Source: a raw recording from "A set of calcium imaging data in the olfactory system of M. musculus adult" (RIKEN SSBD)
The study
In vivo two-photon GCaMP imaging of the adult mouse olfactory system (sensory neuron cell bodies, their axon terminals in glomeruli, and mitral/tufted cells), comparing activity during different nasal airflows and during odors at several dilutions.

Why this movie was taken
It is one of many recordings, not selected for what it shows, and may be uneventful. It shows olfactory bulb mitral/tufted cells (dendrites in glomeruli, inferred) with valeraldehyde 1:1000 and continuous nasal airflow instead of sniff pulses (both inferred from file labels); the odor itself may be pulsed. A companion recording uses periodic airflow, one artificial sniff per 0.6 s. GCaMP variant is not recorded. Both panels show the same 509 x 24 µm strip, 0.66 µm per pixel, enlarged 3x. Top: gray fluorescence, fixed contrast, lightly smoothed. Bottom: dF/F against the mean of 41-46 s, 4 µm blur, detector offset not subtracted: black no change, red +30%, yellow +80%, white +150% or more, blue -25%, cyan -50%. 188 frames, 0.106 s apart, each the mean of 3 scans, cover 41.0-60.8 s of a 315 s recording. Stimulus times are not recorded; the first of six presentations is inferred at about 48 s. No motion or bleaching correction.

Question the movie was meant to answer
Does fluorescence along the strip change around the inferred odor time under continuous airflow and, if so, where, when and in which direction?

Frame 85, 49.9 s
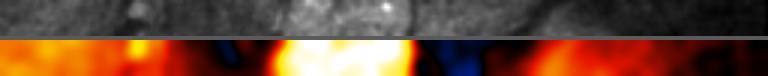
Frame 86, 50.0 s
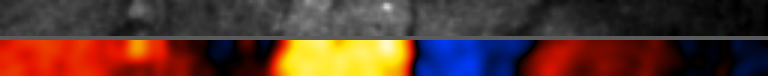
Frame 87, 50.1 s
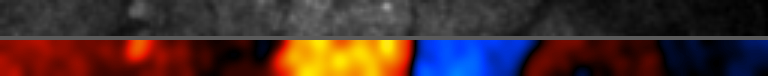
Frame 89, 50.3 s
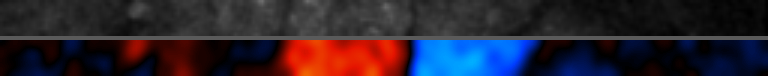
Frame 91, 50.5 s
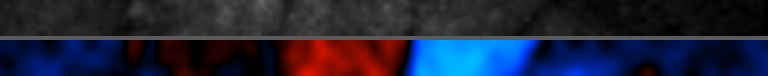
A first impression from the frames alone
Undershoot depth does not follow preceding excitation: one glomerulus goes from about +100% to nearly -40% while larger responders barely undershoot. Seen: both waves excite these output-cell dendrites. They cross baseline by 49.9 s, reach nearly -40% by 50.5 s and recover over 1-2 s. The strongest glomerulus, at 150% or more, decays to baseline with no clear undershoot; the far-end patch, also 150% or more, dips only about 10%. Inference: an after-effect that scales with excitation (afterhyperpolarization, indicator kinetics, pump overshoot) does not explain this. Withdrawal of tonic sensory input or glomerulus-specific inhibition fits better. Detector offset is not subtracted, so the true fractional loss may be larger. My notes say the companion repeats the sequence.

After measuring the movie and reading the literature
After an odor, some excited glomeruli go quiet
For about a second after an odor response in one mouse's smell center, three glomeruli that the odor excited all followed artificial sniffs much less than before, though only two of them dipped far below their resting level and a dimmer excited region went on following the sniffs.

A brief odor response in this strip of presumed mitral/tufted dendrites is followed by a real, glomerulus-specific drop below resting fluorescence. The glomerulus brightest at rest (D) peaks at +161%, crosses baseline at about 49.9 s, bottoms at -57% at 50.5 s with display black as zero (about -40% in the uncorrected color panel) and recovers by about 52 s. The mean dip is 17.7 baseline SDs, with no shift above 0.22 um. The companion repeats the spatial profile (r = 0.96).

The first reader's contrast needs narrowing. Of three patches with larger fractional peaks than D, only the strongest (C, +752% or more, partly clipped) has no undershoot. The left patch (A, +430%) dips 26% and the patch right of D (E, +351%) dips 46%. Detector offset matters: E ranges from -0.45 to -0.14 over plausible pedestals, while D stays deepest.

What cannot be tested comes first: no calcium-insensitive channel, true offset, input imaging, drugs or later presentations. Cause and site are therefore open.

The companion gives one functional test, because each artificial sniff makes a calcium ripple. During the dip its amplitude is 0.05 of baseline in C, 0.17 in E and 0.30 in D, lower than every baseline window, and 0.48 in a small structure; B and F keep 1.27 and 1.05. A is too noisy. Adding the ripple to the continuous-flow traces recovered it at that time, so the steep decay does not hide it. C thus loses sniff-locking without an undershoot, and a general airflow pause is unlikely.

Several measurements go against a simple story. F is excited as much as D in fraction, yet keeps its ripple: 59 of 83 strongly excited bins lost over half of it, not all (0 of 12 weakly excited bins did). Divided by local fluorescence, D still keeps 0.60 of its ripple, so some of its loss may just reflect low signal. Undershoot correlates with peak (rho 0.77) at least as well as with baseline ripple (-0.57), so slow decay masking C's dip remains an equal account, and within-patch relations disagree in sign. F is dim, and its ripple could include out-of-focus light.

Processing: three-scan averaging (0.106 s) cannot create a 1-2 s dip or remove a 0.6 s ripple. Narrow-strip excerpting limits the sample to one field and one presentation per movie. Uncorrected offset biases fractions in dim regions, and out-of-focus light could mix signals.

In print, PMC8059884 links suppressed mitral/tufted calcium to reduced glutamate, and PMC6597857 notes that visible suppression depends on baseline activity. This is a new case of a known kind. The probable source, Iwata et al. 2017, could not be opened. Next: all six presentations with true offset, and sensory-terminal and glutamate imaging.

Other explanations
1. Glomerulus-specific inhibition in the bulb (periglomerular, granule, or presynaptic GABA-B/D2) as the sole cause: about 20%. For: patch-specific, begins as the response ends. Against: PMC8059884 found suppressed calcium nearly always accompanied by suppressed glutamate. Not testable here.
2. Cell-intrinsic afterhyperpolarization, calcium extrusion or indicator nonlinearity: about 20%. For: it could lower both level and ripple; after dividing by local fluorescence D still keeps 0.60 of its ripple; B, least excited, does not dip. Against: C loses its ripple while still above baseline, and D has the smallest fractional peak of A, C, D, E with the deepest dip.
3. Optical or display artefact for D's dip: about 5%. Offset changes fractions but not the D-C contrast; motion at most 1 display px. Hemodynamic darkening is not excluded.
4. Airflow change at odor-valve closure: about 5%. Against: B and F keep full ripple in the companion. Not testable in the continuous-flow movie, where two response waves 0.64 s apart are themselves unexplained.

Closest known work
PMC8059884 (opened, passages read): nearest. Glutamate and calcium imaged in the same mitral/tufted glomeruli; cites sequences of excitation and suppression; suppressed calcium nearly always accompanied by reduced glutamate, attributed to reduced excitatory drive. Same: glomerulus-specific suppression below baseline. What is left as new: the mismatch between post-odor undershoot and preceding peak, and loss of sniff ripple in a glomerulus without undershoot; neither appeared in the passages read.
PMC6597857 (opened, passages read): artificial inhalation, GCaMP6f in mitral/tufted cells; detecting suppression depended on baseline activity. Differs: mainly suppression linked to inhalation.
PMC11908152 (opened, passages read): excited and suppressed glomeruli in one field, concentration-dependent. Differs: nothing on offset undershoot in the passages returned.
PMC7378796 (opened, passages read): sniff-locking in sensory and projection neurons. Differs: no post-odor loss found in the passages.
PMC3578271 (opened, passages read): OFF responses in juxtaglomerular neurons, a possible source of offset inhibition; different cells.
PMC3610170, PMC8127944, PMC7335155, PMC4672005, PMC8474650 (no match): opened and searched; no post-odor undershoot comparison in the passages returned.

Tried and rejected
Whole-frame phase correlation failed on bright response frames (shifts up to 121 px); replaced by local normalized cross-correlation. Exact offset correction is impossible; a pedestal range was used. A hidden undershoot in C was sought with an exponential-plus-floor fit: floor positive in both movies. One linear law from baseline ripple to undershoot over all bins was weak (r = -0.31, rho = -0.23). Ripple loss in A could not be judged. The broader claim that all odor-excited glomeruli lose sniff-locking was dropped because F contradicts it. All ten searches were used.

